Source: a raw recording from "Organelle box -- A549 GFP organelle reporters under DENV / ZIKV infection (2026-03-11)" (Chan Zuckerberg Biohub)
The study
Live A549 human lung adenocarcinoma cells, each well carrying one GFP-tagged organelle marker, were imaged in 3D every 6 h on a spinning-disk confocal, in two uninfected wells, a Dengue virus well and a Zika virus well. Phase was reconstructed computationally from brightfield. For this marker, 9 Zika, 9 Dengue and 17 uninfected fields were filmed.

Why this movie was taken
It is one field of the Zika virus well (D2), part of a systematic collection and not chosen for what it shows. Left panel: GFP-tagged LAMP1, a lysosome marker, as a maximum projection that may not span the full cell depth. Right panel: the same field in label-free phase, one plane. There are 4 frames, at 0, 6, 12 and 18 h after the first; filming began a few hours after virus was added, and the dose is not given. Scale 0.353 µm per pixel. GFP is shown with gamma 0.7 and fixed contrast, and the brightest parts can saturate. Bleaching, drift and focus are not corrected. No channel reports which cells are infected, and cells can move, divide or detach unseen between frames. Fields of one well may overlap and are not independent replicates.

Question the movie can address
Do the LAMP1 signal and the appearance of the cells change over 18 h in a well given Zika virus, and how do they compare with uninfected and Dengue wells?

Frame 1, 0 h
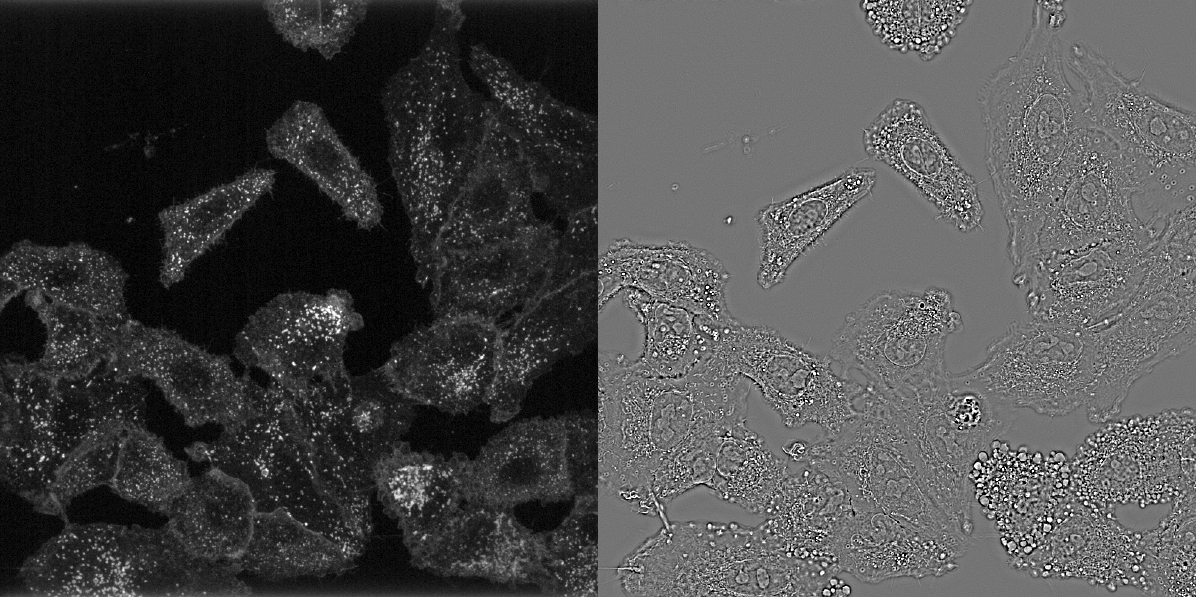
These A549 cells are lung epithelial-derived cancer cells, carrying GFP-tagged LAMP1, a heavily glycosylated protein of the lysosomal membrane. LAMP1 travels from the Golgi to late endosomes and lysosomes, largely by way of the plasma membrane (PMC13193097). Lysosomes then move along microtubules, gathering near the nucleus or spreading outward, as they degrade endocytosed and autophagic cargo. Zika virus needs acidified endosomes to enter A549 cells (PMC6630673) and is known to replicate on remodelled ER, so it could affect this system both early and late.

A few hours after virus addition, most cells are spread and attached, in patches with open space between them. LAMP1 marks many separate puncta that leave the nuclei dark, with a fainter haze and outlined cell edges that probably reflect tagged protein at the surface, perhaps increased by overexpression. Lysosome distribution already varies: many cells scatter their puncta, while a few pack them into a dense cluster beside the nucleus or toward one side.

Several cells are studded with round refractile bodies in phase, and the LAMP1 haze ends in a scalloped edge where these bulge from the margin, so many are probably plasma-membrane blebs. The most crowded also holds the brightest LAMP1 cluster; its right-hand neighbours are beaded too, as is what looks like a pair of cells at the top, split by a LAMP1-lined seam. A small granular round body nearby is probably a dying cell or fragment. Beaded cells are present at this time in uninfected wells as well, so these differences are baseline and cannot be attributed to Zika.

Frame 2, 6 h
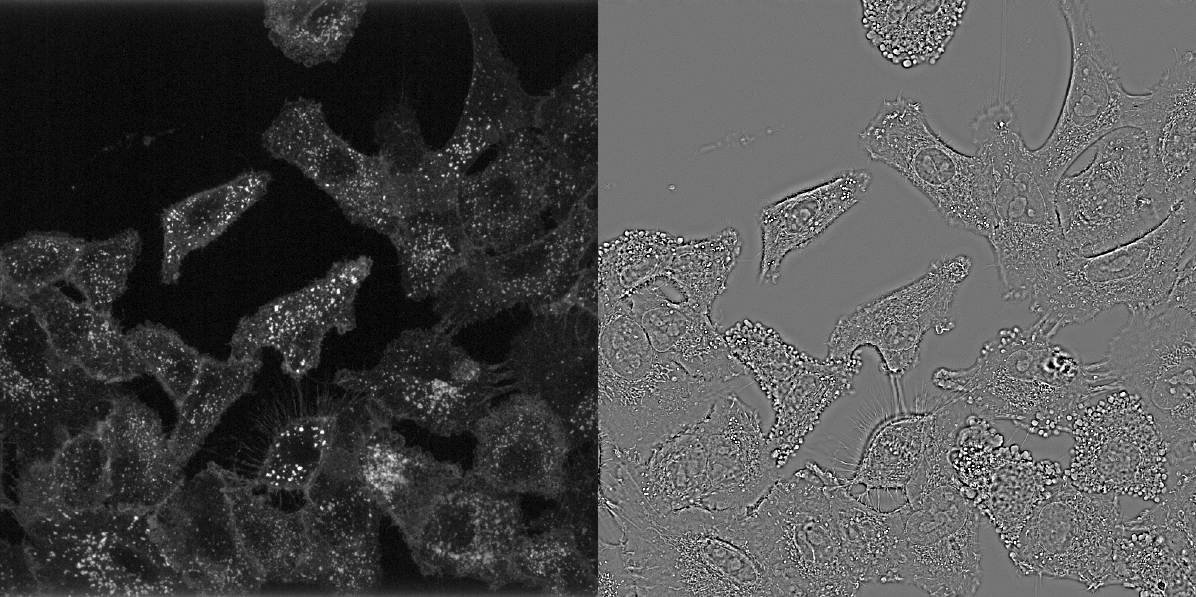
The A549 cells are remodelling their attachments and lysosomes one by one, with no shared LAMP1 response. Cells have crawled and re-formed contacts: one of the two isolated cells now touches the sheet beside it, while the other stayed put. One lower cell has pulled in its margin, leaving fine LAMP1-outlined retraction fibres that mark its former spread area. Its lysosomes are few, bright and rather large, on opposite sides of a dark centre that is presumably the nucleus. Shrinkage before division, migration or stress could each explain this.

The cell that packed its lysosomes to one side has probably become the elongated cell above it, its puncta now spread along its length, so such clustering seems reversible on this timescale. A neighbour keeps its cluster beside the nucleus, now with larger, merged-looking spots, perhaps from fusion or swelling; a round body lies on or in it, possibly the earlier dying fragment.

The heavily blebbed cell remains attached, its LAMP1 cluster still dense, and some of its marginal blebs are now larger. In the left patch, smooth cells have become beaded along their margins, while the top pair and the right-hand neighbour remain beaded. Blebbing is therefore a changing state of many cells, perhaps from contraction or weak adhesion. Zika could contribute, but infection is unmarked.

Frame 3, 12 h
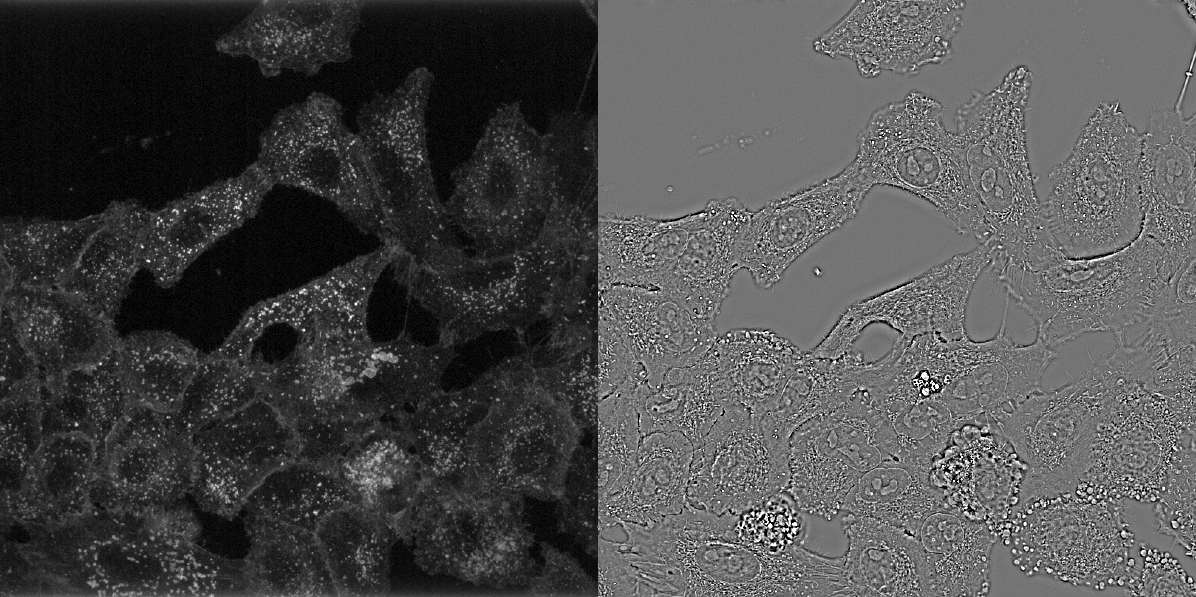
The A549 cells are spreading and reconnecting in the lower field while the upper right sheet opens up, with no sign of a spreading cytopathic effect. The isolated upper-left cell now bridges the left patch and its upper neighbour, and the elongated cell has joined cells at both ends, enclosing gaps; both keep many separate LAMP1 puncta. The upper right sheet has broken into more separate cells, its open area rising from about 16 to 39% since 6 h, so contacts are lost there by migration while others form. At the top, where a beaded pair sat, the visible cell is flatter and has lost most of its blebs, and the beaded cells of the left patch have also smoothed, so that state can be reversible, though focus may exaggerate the change. The shrunken cell with few large lysosomes is no longer identifiable; it may have respread, divided or moved.

Lysosomal change remains local. Beside the elongated cell, probably in the neighbour with the earlier cluster, LAMP1 now marks a chain of swollen compartments, some 3 to 5 µm across against about 1 µm for ordinary puncta, next to a refractile body. This fits fusion, undegraded cargo or engulfed debris. The heavily blebbed cell is more compact, with its LAMP1 cluster intact. A new refractile mass at lower left carries hazy LAMP1 but few bright puncta, and could be a dying cell, a rounded blebbing cell or debris. Zika may contribute to any of these, but nothing here distinguishes it from ordinary stress.

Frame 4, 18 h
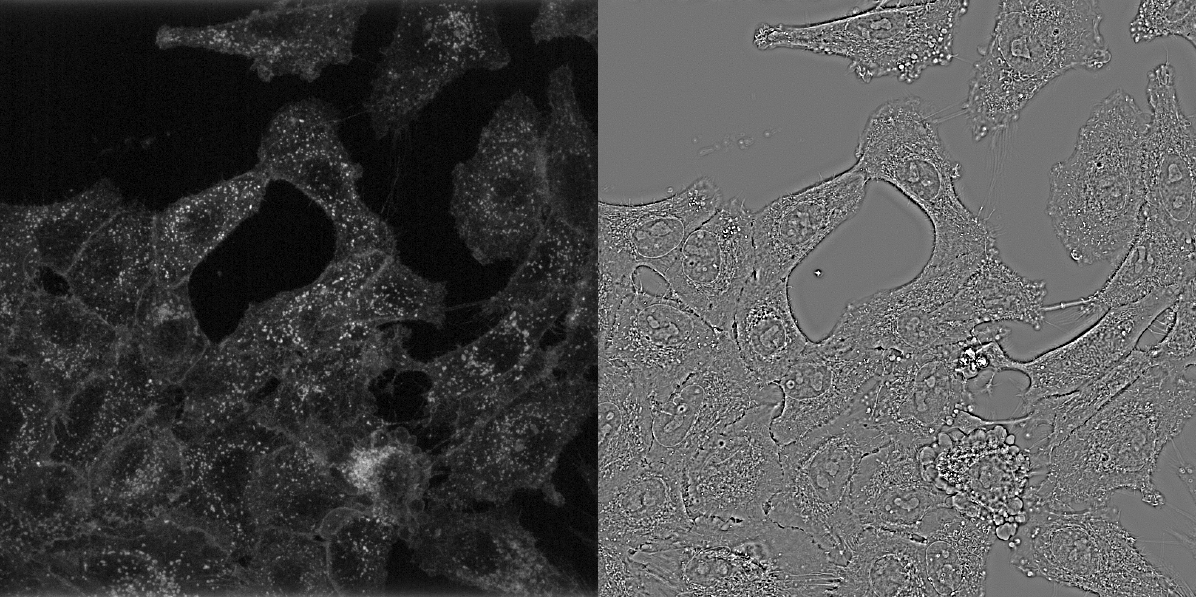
The A549 cells are still migrating and renegotiating contacts, with no common lysosomal response or widespread cell loss. The junction beside the central gap has partly come apart: the upper neighbour stays joined to the elongated cell's patch, while cells to the right have pulled away, leaving a thin tether. The cell trailing long LAMP1-outlined retraction fibres is probably the upper right-hand member of that group, having crawled away. A cell at the gap's lower left now fills the space between the bridging cell and the lower patch, and the gap has shrunk by about a third, from roughly 2,200 to 1,400 µm².

The swollen LAMP1 chain is gone from its former site; a refractile mass nearby has little bright LAMP1. A cell to the right has modestly enlarged compartments around its nucleus: either the chain cell after moving and redistributing them, or a different cell. The refractile mass at lower left has also gone, leaving attached cells beneath, so it detached, was cleared or respread.

The heavily blebbed cell now bears larger blebs, several 4 to 5 µm across and ringed by LAMP1 around a dimmer interior, which points to surface-membrane blebs rather than swollen lysosomes. Its LAMP1 cluster is hazier, with individual puncta less distinct, which may mean deterioration or simply a thicker, less sharply focused cell; its nucleus is still discernible. Its beaded lower-right neighbour now looks flatter and smoother, if it is the same cell.

Zika could contribute, but infection is unmarked, and blebbing that later subsides also occurs in uninfected wells.

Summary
A549 cells use LAMP1-bearing lysosomes to degrade endocytosed and autophagic cargo, positioning them along microtubules. Zika could disturb this system through endosomal entry and ER remodelling. At 0 h, most cells carried scattered LAMP1 puncta around dark nuclei, a few had clustered them, and several were beaded with refractile bodies that look like blebs. By 6 h, cells had re-formed contacts. A shrunken cell held a few large lysosomes and had left retraction fibres, while the side-clustered cell had probably elongated and spread its puncta out. By 12 h, the isolated upper-left cell bridged two patches, the upper right sheet had opened into more separate cells, the beaded top cells had flattened, and one cell near the centre contained a chain of swollen LAMP1 compartments. By 18 h, the central junction had partly separated, the central gap had shrunk, the lower-left sheet was nearly continuous, and the most blebbed cell bore larger LAMP1-ringed blebs and a hazier LAMP1 cluster. Most cells remained attached with discrete puncta throughout. Change was therefore cell by cell, with migration more obvious than damage.

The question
This field shows no change that stands out from the other wells sampled. LAMP1 distribution and cell shape do change, but in individual cells: enlarged lysosomes at 6 h, a swollen chain at 12 h, and one persistently blebbed cell. Cell-covered area rose from about 67 to 76%, so there is no net loss of cover, and puncta per cell area changed little (about 77 to 69 per 1,000 µm²). The brightest LAMP1 signal (99th percentile) fell by about 22%, but it fell by 24 to 29% in three uninfected fields, 29% in another Zika field and 37% in a Dengue field, so the dimming is shared and could be bleaching, focus or culture age. Cover also rose in all those fields. Uninfected fields also contain beaded cells that later flatten, refractile masses, retraction fibres and perinuclear LAMP1 clusters, some brighter than any here. This is one field among few, from single wells, so a small virus effect cannot be excluded. Without an infection label, even the abnormal cells cannot be assigned to Zika. Few cells may have been infected, or it may be too early: in A549 cells given one Asian-lineage Zika clone, no apoptosis was detectable at 24 h and death was first detected at 48 h (PMC6912272).

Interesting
1. The most blebbed cell stays attached from 0 to 18 h with a dense LAMP1 cluster, while its marginal bodies grow and, at 18 h, show LAMP1 rims around dimmer centres. They are probably plasma-membrane blebs carrying surface LAMP1, not lysosomes; the inner granules could still be lipid droplets or vacuoles. Persistence is fairly certain, cause is not. Membrane, lipid and ER dyes, with viral-antigen and death stains, would test this.

2. The top cells, apparently a closely apposed pair with a LAMP1-lined seam, are densely beaded at 0 and 6 h, but the cell visible there is flatter at 12 h. Similar beaded cells, some paired, flatten within 6 to 12 h in uninfected wells, so this looks like a recoverable contractile or poorly spread state, perhaps after division, rather than viral damage. I am fairly confident of the reversal, not of the cause; focus or cell replacement could contribute. Imaging every few minutes in 3D, with a cortical actin marker and infection reporter, would separate these.

3. LAMP1 outlines retraction fibres at 6 and 18 h. Surface LAMP1, which newly made protein passes through on its way to lysosomes (PMC13193097), probably enters membrane left by moving or shrinking cells, perhaps raised by lysosomal exocytosis or overexpression. The fibres are clear, the mechanism is speculative. Staining endogenous surface LAMP1 without permeabilisation, with a membrane marker, would test it.

